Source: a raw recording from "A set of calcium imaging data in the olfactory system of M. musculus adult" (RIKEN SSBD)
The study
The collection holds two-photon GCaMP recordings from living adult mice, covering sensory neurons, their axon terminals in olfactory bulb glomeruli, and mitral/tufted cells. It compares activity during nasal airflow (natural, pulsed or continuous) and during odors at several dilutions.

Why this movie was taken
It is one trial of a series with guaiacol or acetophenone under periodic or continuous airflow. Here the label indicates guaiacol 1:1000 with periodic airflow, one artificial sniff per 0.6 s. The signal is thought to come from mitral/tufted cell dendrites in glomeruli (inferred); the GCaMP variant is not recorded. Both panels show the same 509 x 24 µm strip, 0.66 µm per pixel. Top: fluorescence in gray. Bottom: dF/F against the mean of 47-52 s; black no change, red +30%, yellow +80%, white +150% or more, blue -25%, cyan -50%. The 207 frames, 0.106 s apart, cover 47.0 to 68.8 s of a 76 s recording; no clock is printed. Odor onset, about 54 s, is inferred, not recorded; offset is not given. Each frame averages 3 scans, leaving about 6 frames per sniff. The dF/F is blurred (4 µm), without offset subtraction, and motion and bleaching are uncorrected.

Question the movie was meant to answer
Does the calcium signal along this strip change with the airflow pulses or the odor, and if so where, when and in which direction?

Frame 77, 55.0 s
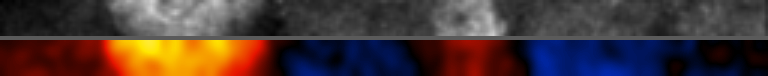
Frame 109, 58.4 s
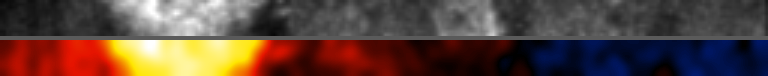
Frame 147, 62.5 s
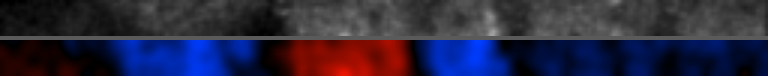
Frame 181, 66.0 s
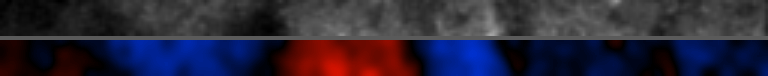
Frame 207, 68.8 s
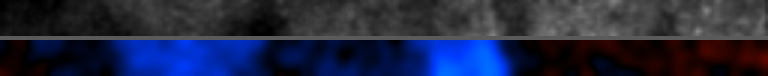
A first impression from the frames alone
After guaiacol the broad glomerulus almost stops following clean-air pulses and regains them slowly: odor may cross-adapt its airflow response. Seen: the clean-air swing of about 16-18% either way is almost absent at 61.8-62.5 s, about a third at 65.4-66.0 s and about half by 68.8 s. The intermediate territory keeps pulsing in the same frames, so air is still arriving. Established: work elsewhere reports that many olfactory sensory neurons respond to airflow as well as odor. Inference: if odor and pressure share a transduction step, strong odor drive would desensitise the airflow response of the same neurons for several seconds. This after-odor loss could therefore show that one receptor population carries both signals.

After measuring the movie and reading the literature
Strong odor temporarily dulls a glomerulus's clean-air rhythm
After about six seconds of a strongly activating smell, one odor-processing unit in a mouse's olfactory bulb followed puffs of clean air at only about a quarter of its usual strength and was still only about half recovered when the movie ended, in both trials of that smell; why is not known.

Many glomeruli here rise and fall with each puff of clean air. Does a glomerulus just driven by odor follow those puffs less well, and does that implicate a step shared by odor and pressure? The second part cannot be settled: only mitral/tufted dendrites were imaged, in apparently one strip of one animal.

The observation holds in 2 of 2 guaiacol trials with pulsed air. Before odor the broad glomerulus swings about 30% of baseline either way. Afterwards it keeps 25%, 37% and 45% in successive 1.8 s windows (29%, 35% and 47% in the repeat), and 53% and 45% at the end. The first value exceeds a shuffled signal, so 'almost stops' is fair. Peaks shrink more than troughs and timing is kept. The intermediate territory keeps its full swing, so air is arriving. The compact glomerulus is a poor control, because it also falls to 45%. Motion, saturation, scan averaging and stray light do not produce the loss.

It is specific to odor and glomerulus. After acetophenone, which suppresses the broad glomerulus, its swing is normal in 2 of 2 trials. Another glomerulus shows the reverse, about a fifth of its small swing left after acetophenone and 80-89% after guaiacol, 2 of 2 each.

Does the loss follow odor drive, as cross-adaptation predicts? Mostly not. Of eight strongly driven region-trials, four fall below half, two are mildly reduced and two are intact. Six with almost no net drive fall to 35-59%, though each had an early transient. Across 24 region-trials the remaining swing follows the post-odor signal level (rho 0.84) better than the mean odor response (rho -0.49), although lost peaks themselves lower that level. During acetophenone, suppression without visible excitation nearly abolishes the broad glomerulus's air rhythm. Its odor response to guaiacol also hardly declines, though saturation could hide this. All this favours a general after-suppressed state over desensitisation by drive alone.

Two points keep an input-side cause open. In continuous flow the broad glomerulus returns to its resting level within about four seconds, while the pulsed swing is still near half; this compares different trials. Published glutamate imaging finds that mitral/tufted suppression usually mirrors reduced input.

Odor-to-odor habituation is well documented. What is left as new is its clean-air counterpart in the first seconds; no opened paper reports it, but the likely source and two relevant papers could not be read. I rate this a solid, small-sample observation with an untested mechanism.

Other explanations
1. Inhibition or afterhyperpolarisation within the bulb (about 40%). For: during acetophenone the same broad glomerulus falls 43-48% and its swing drops to +-8-11% from +-29% with no visible excitation (2 of 2), so suppression alone can remove most of the rhythm; swing tracks post-odor mean (rho 0.84); compact troughs go below their pre-odor level, 0.68 to 0.49. Against: that acetophenone suppression clears within about 2 s of odor end while the guaiacol loss lasts over 8 s; published glutamate imaging found little evidence for mitral/tufted suppression by such inhibition. The acetophenone suppression may itself arise at receptors.

2. Presynaptic inhibition or vesicle depletion at sensory terminals. Fits glomerulus specificity and kept phase as well as sensory-neuron adaptation does. Counted within the input-side 45%; not separable here.

3. Indicator non-linearity: low resting calcium shrinks transients (about 10% as main cause). For: rho 0.84. Against: swing/mean also falls, 0.30 to 0.15, in the broad glomerulus, while the compact one at equally low mean keeps 0.23-0.24.

4. Residual guaiacol masking the pulses (about 4%). For: odor offset not recorded. Against: F is below baseline.

5. Motion, bleaching, averaging, stray light or weaker airflow (about 1%). Tested or contradicted by neighbours.

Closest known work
Nearest opened: PMC4585128: 30 s of odor reduces later odor responses of mouse glomeruli for minutes, attributed to peripheral adaptation, with cross-habituation between similar odors. Same: odor history reduces a glomerulus's later response. What is left as new: the test stimulus here is clean-air pulses rather than odor, with sub-second resolution in the first 8 s.

PMC8474650 (passages read): mitral/tufted output adapts to repeated odor beyond its input; asks how long recovery takes. Odor-to-odor; supports the bulbar rival.

PMC8059884 (passages read): mitral/tufted suppression nearly always accompanied by reduced glutamate; no clean-air test after odor in passages read.

PMC8369031 (passages read): review of adaptation; no airflow cross-adaptation in passages seen.

PMC3027679 (passages read): clean airflow patterns rat mitral/tufted cells and LFP; no post-odor loss in passages seen.

PMC13116878 (passages read): cites airflow responses in about 50% of glomeruli in axons and 80% in mitral dendrites.

PMC7378796, PMC3610170, PMC4672005 (passages read): sniff-locking and sniff-by-sniff odor adaptation; none reports this in passages read.

Not openable: Patterson et al. 2013, odor 'afterimage' (PMC3761593), and Connelly et al. 2015, odorant-receptor mechanosensitivity (PMC4299258). Either, or the source paper, could be closer.

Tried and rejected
Motion, repeated frames, saturation, an edge effect, scan averaging and stray light from neighbours were tested and rejected. My earlier reading that the loss follows strong excitation was withdrawn: the intermediate territory is driven by guaiacol and keeps 112%, while compact (guaiacol), right2 and far-left (acetophenone) lose swing with almost no net excitation. The far-left region is very dim (F0 0.04-0.06) and possibly mixed with out-of-focus light; it is counted but given little weight. Dropping it leaves rho at 0.89 with post-odor mean and -0.64 with odor mean. The right-hand glomerulus before about 63.5 s in the acetophenone trials was not used, because its odor response is still decaying; its pre-odor swing is only about 10%. The intermediate territory in acetophenone goes silent and then rebounds to about three times its swing (ratio 2.97-3.05, 2 of 2), which was noted but not pursued.

